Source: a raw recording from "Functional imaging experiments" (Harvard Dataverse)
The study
Two-photon imaging of one mushroom body output neuron type per fly (MBON03, MBON04 or MBON22) in 27 tethered Drosophila, single- or group-housed, in five 5-min trials: alone, before, during, and 1 h and 2 h after a second fly enters the arena.

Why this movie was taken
It is trial 4 of 5 for one adult female, group-housed (inferred from "gro"), head-fixed on an air-supported ball, with the second fly still present after 1 h; the alone trial is the control. MBON22 (MBON-calyx) neurites express GCaMP6s and tdTomato. One field, three panels: top, GCaMP6s (green, calcium); middle, GCaMP6s dF/F (black 0 or less, through purple and orange, to pale yellow 1 or more; F0 is each pixel's 20th percentile, dim pixels damped); bottom, tdTomato (magenta, calcium-insensitive). Single plane, 0.386 µm/pixel, orientation unknown; 300 frames, 1.00 s apart, each the mean of 8 raw frames, so faster events are blurred. Rigidly aligned on tdTomato, smoothed; edges filled by reflection. Contrast is set per movie. Focal drift, deformation and bleaching are uncorrected; changes shared with tdTomato may not be calcium. The authors excluded the first minute because scan onset appeared to affect fluorescence. No timed stimulus; walking and encounters are not shown.

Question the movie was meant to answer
Does calcium in MBON22 neurites change over the trial, where and when, and does tdTomato change too?

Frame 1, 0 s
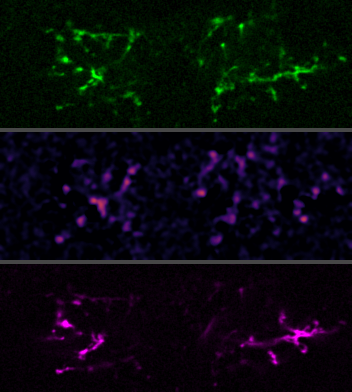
MBON22 is an unusual mushroom body output neuron. From other work, its dendrites branch in the main calyx, the pedunculus and the ventral lateral horn, and its terminals reach the crepine on both sides (PMC4273437). In the calyx, projection neurons bring mainly olfactory signals to the dendrites of Kenyon cells (PMC7909955). The movie does not say which of these neurites it shows. Input that depolarises MBON22 should admit calcium, brightening GCaMP6s, while tdTomato reports only how much neurite lies in the plane. The experiment asks whether this neuron's calcium activity changes when a fly has company; here the second fly has already been present for an hour.

At this moment the neuron shows two groups of thin, beaded branches, cut into fragments because the arbor leaves the optical plane. Their beads could be synaptic swellings, but no synapse is labelled. GCaMP6s is moderately raised in patches: several short segments, twigs and beads stand out, with part of a forked neurite, whereas the long, thick branch is bright in both fluorophores yet near its own baseline. Some thin branches are clear in GCaMP6s but faint in tdTomato, which may reflect reporter distribution as much as resting calcium.

These patches might be local calcium, but focus or scan onset could also produce them, and one frame cannot link them to the other fly.

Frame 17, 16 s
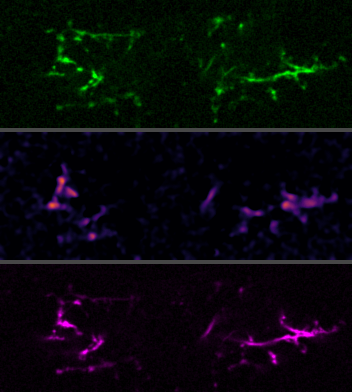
MBON22's preparation begins with a fall in GCaMP6s, most likely a response to scan onset, while its arbor also shifts through the optical plane. In the first 5 s the GCaMP6s-rich, tdTomato-poor twigs lose about a third of their GCaMP6s signal, although their tdTomato hardly changes. By 16 s they are still 20 to 25% below baseline. Loss of focus should not spare tdTomato, and bleaching should not reverse under continued scanning. Calcium in these twigs may therefore have dropped, perhaps because the fly senses the laser, though a photochemical effect on GCaMP6s cannot be excluded.

The strongest dF/F, at 11 s, has another cause. It sits in compact spots on side twigs and near branch ends, and the brightest side twig roughly doubles in tdTomato as well, while the thick branch and most other neurites lose 30 to 50% of theirs. It fades over the next few seconds, so the tissue probably moved in depth and came back, perhaps as the fly moved. Several patches from 0 s recur faintly at 11 s, which favours focus for those too.

By 16 s the thick branch is more continuous and a short oblique neurite between the two groups has come into view, in both fluorophores. The thick branch is already above baseline with its tdTomato near average, so a small calcium rise may be starting there.

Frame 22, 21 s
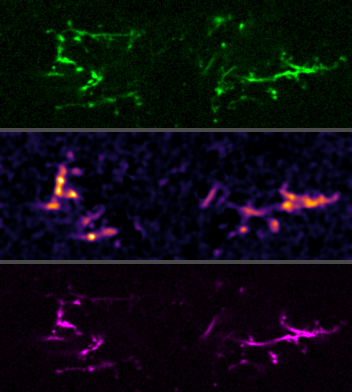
MBON22 now shows its first clear calcium rise, probably because a shared depolarisation is admitting calcium into much of the imaged arbor. dF/F weakens at 17 s, then climbs together in both groups of branches and peaks at 21 to 22 s, along the thick branch, its twigs and several beaded neurites of the other group. The thick branch reaches about 60% above its resting GCaMP6s level while its tdTomato rises by less than 10%, so more neurite in focus does not explain the increase there.

Movement contributes elsewhere. The short oblique neurite fades around 17 s and returns in both fluorophores, and the upright beaded branch gains tdTomato too. The forked neurite is only modestly raised.

The GCaMP6s-rich, tdTomato-poor twigs climb over the same seconds, but only back to baseline from their early fall. Recovery from scan onset therefore overlaps this rise and may add to it. The faint lift between neurites also occurs in tdTomato, so it is background rather than calcium. The weaker pattern at 16 s may already have contained calcium. Nothing here ties the rise to the other fly.

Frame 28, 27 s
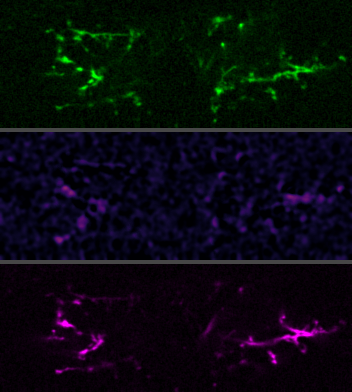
MBON22 is returning toward baseline, probably because its depolarisation has ended and pumps and exchangers are clearing the calcium that entered. dF/F holds near its peak until 22 to 23 s, then falls together in both groups of branches, most steeply by 24 s. In the thick branch and its lower side twig, tdTomato changes by only a few percent between 22 and 24 s, so neurite leaving focus does not explain the loss. A decline over a few seconds also suits GCaMP6s, which unbinds calcium slowly, so the calcium itself may have fallen sooner. This strengthens the case for a shared calcium transient at about 21 s.

The upright beaded branch and the oblique neurite are less clean witnesses. Both lose over a tenth of their tdTomato by 24 s and a quarter to a third by 27 s, so tissue movement adds to their dimming. Twigs rich in GCaMP6s but poor in tdTomato stay at their baseline throughout, so they seem not to have shared the decline.

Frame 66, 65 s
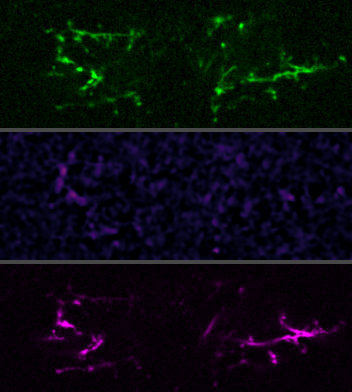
MBON22 is repeatedly active, with calcium rising across much of the imaged arbor at 33 s and again from about 57 to 61 s. Each time, the thick branch, its side twigs and the beaded neurites of the other group brighten together, and the thick branch reaches about 50% above rest in both. Between them it sinks below its earlier level from about 40 to 50 s, and it is near baseline again by 65 s. The thick branch and lower side twig do this with tdTomato nearly constant, so shared bouts of depolarisation probably drive these transients. A transient this late also makes scan onset a weaker explanation.

The 59 s rise looks stronger because depth adds to it: the oblique neurite and upright branch are also clearer in tdTomato then than at 33 s, and the oblique neurite dims in both fluorophores by 65 s.

At 52 s the side-twig spots are patchier and the oblique neurite is dim in tdTomato, so movement probably contributes. The responding neurites are again mostly tdTomato-rich; GCaMP6s-rich, tdTomato-poor twigs change little. Those twigs might belong to another labelled cell or couple weakly to this one's activity, but the movie cannot tell. The trigger also remains unknown.

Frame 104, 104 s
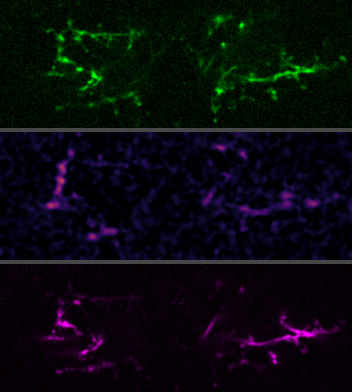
MBON22 keeps producing shared calcium rises that last several seconds: its arbor is raised at 71 s, lower by 78 s, raised most at 81 s and still raised at 84 s, then low at 90 and 98 s. At 81 s the thick branch, its side twigs and the beaded neurites of the other group rise together, the thick branch by nearly half, while its tdTomato stays within a few percent. Shared bouts of depolarisation remain the likeliest cause. No regular rhythm or trigger can be read from this.

The neuron's pattern at 104 s is different and probably owes much to movement. The upright beaded branch, a short neurite at its base and the oblique neurite gain dF/F, but they are also clearer in tdTomato, whereas the forked neurite and side twig stay near baseline. Two GCaMP6s-rich, tdTomato-poor spots brighten too, although they responded little before. A focal shift could explain this mixture, with perhaps a small calcium rise beginning in the thick branch, whose tdTomato changes less.

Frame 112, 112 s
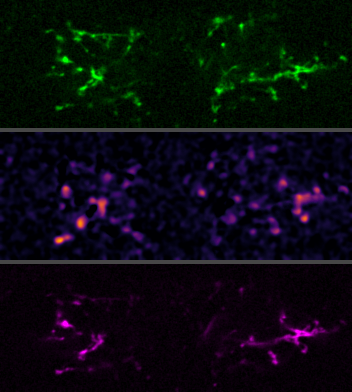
MBON22 has a shared calcium rise from 105 to 111 s, overtaken at 112 s by its arbor shifting in depth. From 105 s the thick branch, its junction and lower side twig stay about 30% above rest, then climb to 40 to 50% at 111 s, with the forked neurite and nearby beads joining. tdTomato in the thick branch stays within a few percent, so a depolarisation sustained or repeated over several seconds explains this better than focus. At 109 s the oblique neurite and upright branch sharpen briefly in tdTomato, recalling 104 s, but the thick branch stays raised through it.

By 112 s the upright branch has broken up and the oblique neurite and part of the thick branch have dimmed, in both fluorophores. The strongest dF/F now sits in the forked neurite, isolated beads and a short branch end. This mosaic resembles 11 s, which makes movement in depth, perhaps from the fly's own behaviour, the likelier cause of the compact spots. The thick branch is still raised although its tdTomato has fallen by about a tenth, so calcium probably remains high underneath.

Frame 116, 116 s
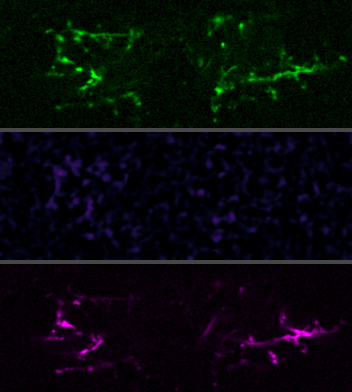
MBON22 is back near its resting calcium level by 116 s, because a calcium rise has ended and its arbor has settled back toward its usual focal plane. The compact hot spots of 112 s persist to 114 s, then most of their dF/F vanishes by 115 s, with only faint traces left at 116 s. In the same step tdTomato shows the upright beaded branch rejoining and the oblique neurite sharpening. This coincidence, and a collapse more abrupt than the decline after 21 s, support movement in depth as the main cause of the mosaic.

The thick branch shows the calcium loss more directly. At 113 s it and its lower side twig are still about 30% above rest; by 116 s they are at baseline, although their tdTomato is slightly higher than at 113 s. Calcium was therefore probably cleared over those seconds. The low value at 114 s is not evidence for this, because the thick branch also loses a fifth of its tdTomato in that second. The forked neurite and its neighbouring bead lose dF/F while staying bright in tdTomato, which fits the same clearance. The neuron is probably quiet between bouts.

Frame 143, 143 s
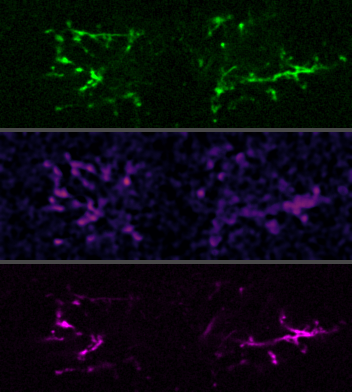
MBON22 probably begins another shared calcium rise between 139 and 143 s, after about 20 s with little sign of one and a spell near 130 to 139 s when its GCaMP6s is lower than before. By 143 s dF/F lifts along the thick branch, strongest around its junction, and through the forked neurite and beaded pieces of the other group. The thick branch gains nearly half of its resting signal while its tdTomato changes by about 5%, so depolarisation admitting calcium explains this better than focus.

The earlier changes differ. Compact spots appear at 121 s, fade to near baseline by 129 s and return in much the same places at 132 to 134 s, each time as the oblique neurite dims in tdTomato. At 137 s the arbor has moved the other way: the upright and oblique neurites brighten in both fluorophores, while the thick branch junction stays dark. This is the mosaic of 104 s with little calcium behind it, and shows what depth alone can do.

At 143 s the long thin neurite and other GCaMP6s-rich, tdTomato-poor twigs also brighten, but they gain tdTomato too. Depth can explain much of that, so their apparent independence still stands.

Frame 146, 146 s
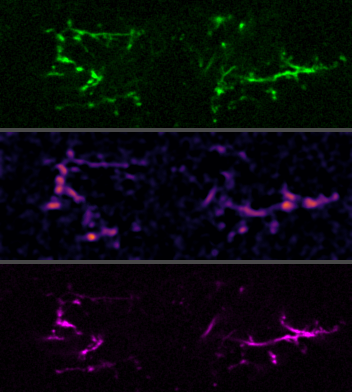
MBON22 stays moderately raised after 143 s, while its arbor shifts in depth. At 144 and 145 s the thick branch has fallen from about a third above rest to a fifth, so the rise that appeared at 143 s is weakening. At 146 s it returns to about a third, with only a few percent more tdTomato. A brief second calcium entry is therefore possible, with sharper focus adding a little.

Other neurites mostly follow depth. From 145 s the oblique neurite, the upright beaded branch and the lowest beaded neurite gain dF/F, and the same neurites become sharper or more continuous in tdTomato. The forked neurite falls close to baseline, but its tdTomato also slips slightly, so its quietness does not rule out a shared response. A narrow gap remains in the thick branch just beyond the junction.

The comparison with 137 s separates the two causes. That frame has a similar tdTomato pattern, yet its thick branch and junction stayed at baseline, whereas here both are about 30% above rest. Depth therefore explains the upright and oblique neurites, and some added calcium probably explains the thick branch.

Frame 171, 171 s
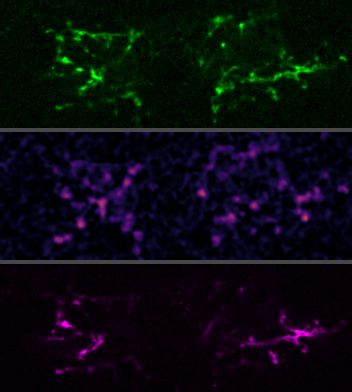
MBON22 has another shared calcium rise at 153 to 154 s, between shifts of its arbor's position. By 148 s the mosaic of 146 s has faded to a faint outline. By 153 s dF/F is strong in the upright beaded branch, its basal neurite and the thick branch, now including the junction, and the forked neurite joins weakly. The thick branch reaches about 50% above rest while tdTomato looks much as it did at 150 s. The long thin, tdTomato-poor neurite hardly changes, so it again seems not to share the response. By 159 s the arbor is near baseline, as expected once calcium is cleared.

A weaker rise at 163 s is strongest at the upright branch's base and the thick branch. It sinks by 167 s but returns at 169 to 170 s, when the thick branch is about a third above rest and the upright branch is raised too, with tdTomato little changed in the thick branch. MBON22 is therefore moderately active through much of this stretch.

By 171 s dF/F lies in scattered beads, twigs and the forked neurite, while tdTomato shows the upright branch broken and the oblique neurite and part of the thick branch dimmer. This resembles 11 and 112 s, so movement in depth is likelier than local calcium.

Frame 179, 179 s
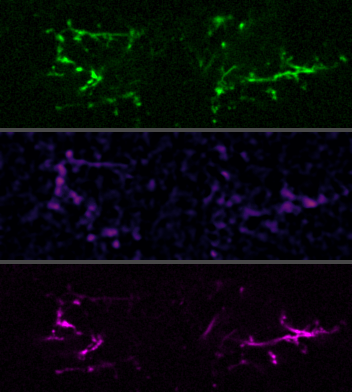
MBON22 probably has another modest shared calcium rise, clearest around 175 to 176 s, overlapping with its arbor's return from the depth reached at 171 s. From 172 s dF/F shifts from scattered beads to the thick branch junction, and by 175 s it also runs through the upright beaded branch and forked neurite, with haze between neurites. Refocusing may explain part of the upright branch's gain, because that branch rejoins in tdTomato.

The decline is better evidence for calcium. Between 176 and 179 s dF/F falls around the junction and almost disappears from the forked neurite, while tdTomato stays clear in both and the thick branch looks, if anything, sharper. Loss of focus should not do that, so calcium was probably being cleared after a brief depolarisation.

At 179 s the remaining dF/F in the upright branch, lowest neurite and long thin neurite weakly recalls the mosaics at 104 and 146 s. The oblique neurite is again sharp in tdTomato, so this remnant probably reflects depth more than activity.

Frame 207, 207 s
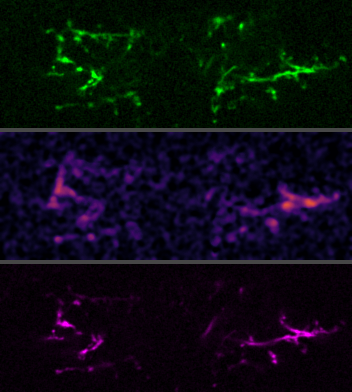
MBON22 has a clear shared calcium rise by 207 s after a quiet spell of roughly 15 s, probably because a new bout of depolarisation is admitting calcium through much of the imaged arbor. The remnant of 179 s fades first: the thick branch is close to baseline by 188 s and stays low to about 200 s. Even at 196 s, when the upright and oblique neurites sharpen in tdTomato as at 137 s, the thick branch stays near baseline. From 203 s dF/F climbs strongly around its junction and side twigs, in the upright beaded branch and, less so, in the forked and lowest neurites.

The thick branch goes from a few percent to almost 50% above rest between 202 and 207 s, while its tdTomato changes by about 3%, so better focus cannot explain the rise. The haze between neurites rises as well, but it does so in tdTomato too and is tiny beside the branches, so it is background rather than calcium.

The long thin, tdTomato-poor neurite is faintly raised at 198 s, while the thick branch is quiet, and joins only weakly now. This supports its weak coupling to the shared response. The trigger remains unknown.

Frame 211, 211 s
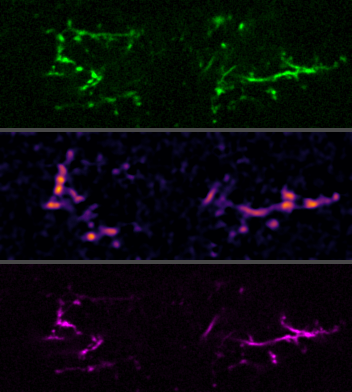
MBON22's shared calcium rise continues through 211 s, dipping only partly, while its arbor shifts in depth. The thick branch falls from nearly half above rest at 207 s to about 30% at 210 and 211 s, and its lower side twig stays about a third above rest. tdTomato in both changes little. Calcium entry therefore probably weakened without stopping.

Depth reshapes the rest. The oblique neurite, the upright beaded branch and part of the lowest neurite gain dF/F, mainly from 209 s, as the oblique neurite sharpens strongly in tdTomato. The forked neurite fades to baseline by 210 s, but its tdTomato drops by about a tenth over the same seconds, so focus explains part of its loss. In the thick branch the signal spreads toward its inner end but splits just beyond the junction.

This resembles 104, 137 and 146 s, suggesting a return to that depth. At 137 and 196 s, however, the thick branch stayed near baseline with much the same tdTomato pattern, so its brightness now needs calcium as well as position.

The long thin neurite brightens only from 208 to 210 s, and its tdTomato rises too, so some of its earlier fluctuations may also reflect depth.

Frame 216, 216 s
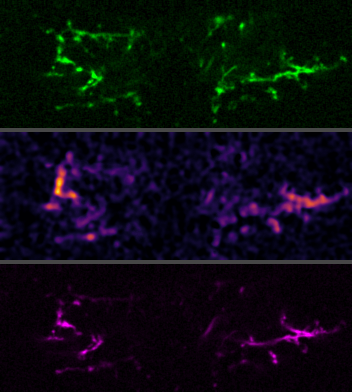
MBON22 remains active, and its calcium climbs again by 216 s, while its arbor continues to move in depth. The thick branch recovers from about 30% above rest at 210 to 211 s to 40 to 50% between 212 and 216 s, and its lower side twig follows, although tdTomato in both stays within a few percent. Together with 205 to 211 s, this makes one bout lasting more than ten seconds, the longest so far, rather than a separate brief event. A run of closely spaced depolarisations, or a prolonged one, could sustain it.

The oblique neurite tracks the movement instead: its dF/F weakens at 213 to 214 s, recovers at 215 s and falls again at 216 s, broadly following its sharpness in tdTomato. The gap beyond the thick branch junction begins to fill from 212 s. The forked neurite regains dF/F at 213 to 214 s, as its tdTomato returns, and keeps part of it.

The upright beaded branch is strongest at 215 to 216 s, yet is no clearer in tdTomato than at 211 s, so renewed depolarisation explains its gain better than focus.

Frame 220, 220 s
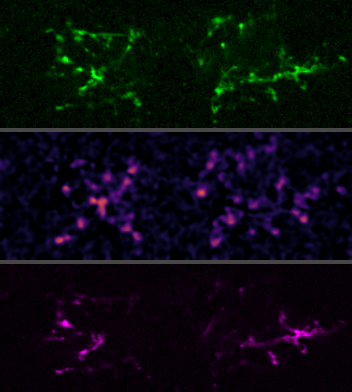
MBON22's long calcium bout ends by 220 s while its arbor moves in depth, in two steps with a partial return between them. The upright beaded branch loses much of its dF/F by 217 s, although its tdTomato is still clear, which suits calcium being cleared there first. At 218 s the oblique neurite dims in tdTomato and compact spots appear. It sharpens again at 219 s, then fades at 220 s as the upright branch breaks up in both fluorophores.

The thick branch helps separate the two processes. It and its lower side twig stay 30 to 40% above rest through 219 s, even during the first shift, but are close to baseline at 220 s. The thick branch loses an eighth to a sixth of its tdTomato in that last step, so depth speeds the fall. The side twig's tdTomato drops less, so less calcium is likely as well.

The remaining spots, including the upper fork and a thin neurite now visible leading away from it, recall 11, 112 and 171 s, so depth explains them better than local activity.

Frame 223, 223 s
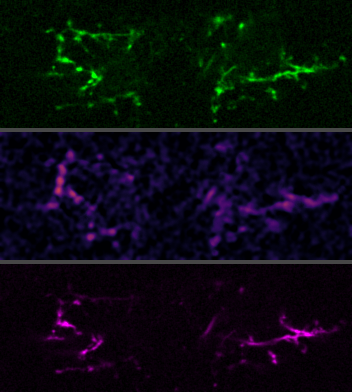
MBON22 is probably near its resting calcium level at 220 to 221 s, and at 223 s a modest shared calcium rise begins as its arbor moves back in depth. The compact spots of 220 s weaken over the next two seconds, in the fork, the thin neurite leading from it and the bead near the oblique neurite. Meanwhile the oblique neurite sharpens progressively in tdTomato. The thick branch stays close to baseline at 221 s, which supports the view that the preceding bout had ended.

At 223 s dF/F appears in the upright beaded branch, the oblique neurite and parts of the lowest neurite, just as the upright branch rejoins in tdTomato, while the fork becomes faint. This resembles 104, 146 and 211 s, so depth contributes to these neurites.

The thick branch, its junction and the lower side twig also climb to about a quarter above rest. Their tdTomato changes by only a few percent between 222 and 223 s, and in comparable positions at 137 and 196 s the thick branch stayed near baseline. Weak depolarisation is therefore likelier than focus alone. The quiet fork is poor evidence against it, because the fork tends to leave focus at this depth.

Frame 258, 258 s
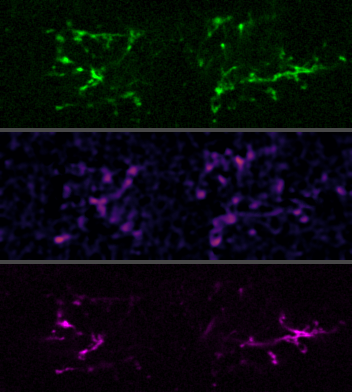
MBON22 is active through much of this interval. A calcium rise at 233 s lifts the thick branch nearly 40% above rest before it falls again by 236 s. A stronger bout follows from about 241 to 251 s, peaking at 243 s, when the thick branch is more than half above rest, and again at 250 to 251 s. The lower side twig, the beaded neurites of the other group and, weakly, the fork follow the same course, while tdTomato in the thick branch stays within about 6%. Sustained or repeated depolarisation explains that better than focus.

Depth shapes some frames within the bout. At 246 s the upright branch and oblique neurite are sharper in tdTomato and the fork is only slightly raised, as at 211 s, yet the thick branch is still about 40% above rest. At 252 s dF/F collapses in the thick branch within about a second although tdTomato keeps its outline. Calcium was probably being cleared, but the step is abrupt for GCaMP6s, so a slight depth shift may have sharpened it.

By 258 s the upright branch has broken up and the oblique neurite has dimmed in tdTomato. The scattered dF/F, including the thin neurite leading from the fork, recalls 220 s, so movement in depth is likelier than local activity.

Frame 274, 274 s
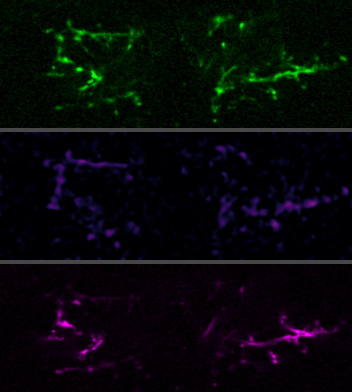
MBON22 shows no clear shared calcium rise until the end of this interval. It probably stays near its resting level while its arbor moves back toward its usual depth. By 261 s the upright beaded branch has rejoined and the oblique neurite has sharpened in tdTomato, and dF/F moves from the scattered spots of 258 s into the upright branch and lowest neurite. The thick branch stays at or below baseline, lowest at 263 s, which argues against a common depolarisation. Most of this dF/F is gone by 263 s, partly returns at 266 s with the oblique neurite, then weakens by 271 s. At 266 s the thick branch is dark although the oblique neurite is as sharp as in the 246 s mosaic, so here depth alone is enough.

From 272 to 274 s the thick branch, its junction and the lower side twig lift to about a fifth above rest while their tdTomato changes by only a few percent. A weak calcium entry is therefore likely, though the fork barely responds. The long thin neurite is also raised at 269 s and slightly at 274 s, probably through depth, though calcium of its own cannot be excluded.

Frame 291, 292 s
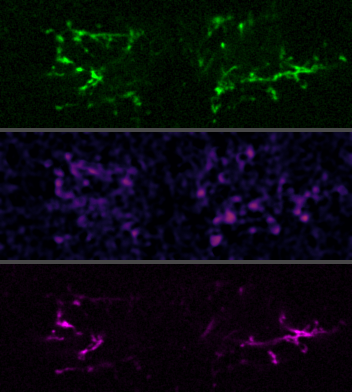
MBON22 has a shared calcium rise peaking at 275 to 276 s, already falling by 277 s, and a weaker one near 283 to 285 s, before returning close to baseline by 289 s. At 275 s the thick branch and its junction reach about 40% above rest, and the upright beaded branch, the lower side twig and, less so, the fork join. Their tdTomato changes by only a few percent, so the weak calcium entry suspected at 274 s was probably its start. At 280 s the upright branch, lowest neurite and thick branch remain modestly raised, with a weak fork.

Around 284 s the upright branch brightens most and is somewhat clearer in tdTomato, so depth adds to it. The thick branch is only about a quarter above rest, which makes this rise less certain. By 289 s it has lost its dF/F although it remains clear in tdTomato, which suits calcium clearance.

By 292 s dF/F reappears in beads and tdTomato-poor twigs inward of the thick branch and in a small loop below its junction. The thick branch and fork barely join, the loop sharpens in tdTomato and the thick branch dims slightly, so movement is likelier than shared depolarisation; local calcium in the twigs remains possible.

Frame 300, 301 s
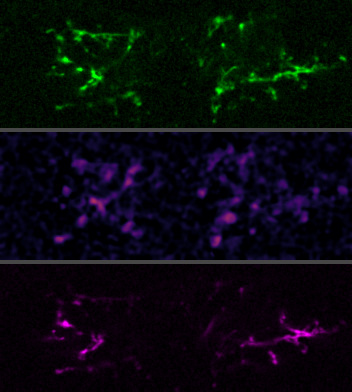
MBON22 ends the trial with modest shared calcium rises at 293 s and from 296 to 299 s, then a pattern better explained by its arbor moving in depth. At 293 s the thick branch and its lower side twig climb to about 30% above rest although their tdTomato is at or just below average. By 294 s this is fading, along with the spots of 292 s. At 295 s dF/F runs through the upright beaded branch, the oblique neurite and the thick branch, with two spots on the lowest neurite but a quiet fork, the familiar depth mosaic. From 296 to 299 s the thick branch climbs to about 35% and the side twig and fork join, while tdTomato in the thick branch stays within a few percent, so a depolarisation is likely.

At 300 s the strongest dF/F jumps to the fork, the thin neurite leading from it and isolated beads. The upright branch breaks up and the oblique neurite dims in tdTomato, as at 220 and 258 s; by 301 s the spots weaken as the oblique neurite partly recovers.

Over the trial, MBON22 had repeated, irregular calcium bouts, clearest around 21, 59, 205 to 219 and 241 to 251 s. Linking them to company needs the alone trial and behaviour.

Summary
MBON22's dendrites, from other work, lie in the calyx, pedunculus and lateral horn (PMC4273437), so synaptic input that depolarises them should admit calcium; which of its neurites are imaged is not stated. Here the neuron had repeated, irregular calcium bouts lasting from about 2 to 15 s. The thick branch, its side twigs and beaded neurites of the other group rose together, the thick branch by 40 to 60% at the stronger peaks, while its tdTomato changed by less than about 8%. The clearest bouts are at 21, 33, 57 to 61, 81, 105 to 111, 153 to 154, 205 to 219, 241 to 251 and 275 s. Weaker ones come near 71, 143, 163 to 178, 223 to 226, 233, 284, 293 and 296 to 299 s. Quiet spells fall at about 40 to 50, 129 to 139, 188 to 200 and 258 to 271 s.

Scan onset left its own mark: GCaMP6s in tdTomato-poor twigs fell by about a third in 5 s and recovered by about 20 s. Movement in depth added two mosaics. Scattered spots appeared at 0, 11, 112, 121, 132, 171, 220, 258 and 300 s as neurites broke up or dimmed in tdTomato, and were fading at 301 s. The upright and oblique neurites stood out at 104, 137, 146, 196, 211, 246 and 266 s. At 137, 196 and 266 s the thick branch stayed near baseline in that mosaic, so its brightness at 146, 211 and 246 s needs calcium too.

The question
Largely answered. Calcium in MBON22 changes over the trial, strongest around the thick branch and its side twigs and shared by much of the other group. The best evidence is at 56 to 65, 202 to 207, 239 to 243 and 273 to 275 s, when dF/F changes without a matching tdTomato change. The 21 and 33 s rises fall in the minute the authors excluded, and the first overlaps recovery from scan onset. tdTomato also changes, clearly in the scattered mosaics, where movement is the likelier cause, and it bleaches by roughly a fifth. The haze between neurites follows tdTomato and is not calcium. Whether company drives any rise is not shown: in the same fly's alone trial, tdTomato-corrected fluctuations were about as large (a 5 to 95% spread of 0.26 against 0.30), and after 2 h they were half as large. This is one fly, in planes that differ slightly, without behaviour.

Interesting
1. GCaMP6s-rich, tdTomato-poor twigs hardly followed the shared rises (correlation near zero, about 0.4 in the long thin neurite), yet fell together after scan onset. They began the alone trial low too, and dipped there near 130 to 155 s without the thick branch. They may belong to another labelled cell, or be weakly coupled branches. Confidence is moderate that they differ, low on why; their smaller fluctuations partly follow tdTomato. Single-cell labelling with volumetric imaging would test this.

2. The arbor revisits similar depths: the scattered tdTomato patterns resemble one another and are opposite to the upright-and-oblique pattern. Stereotyped movements, perhaps walking or proboscis extension, could displace the brain repeatedly. I am fairly confident of the recurrence, but its cause is a guess. Synchronised video and fast z-stacks would test it.

3. Shared bouts came irregularly without a timed stimulus. The forked neurite kept much the same time course as the thick branch but at roughly a quarter of its amplitude, and often looked quiet because it left focus. Odour from the other fly, self-motion or internal state could trigger the bouts. Confidence is high for the bouts, low for their trigger. Aligning volumetric calcium to encounters and walking, then blocking olfactory input, would separate these explanations.

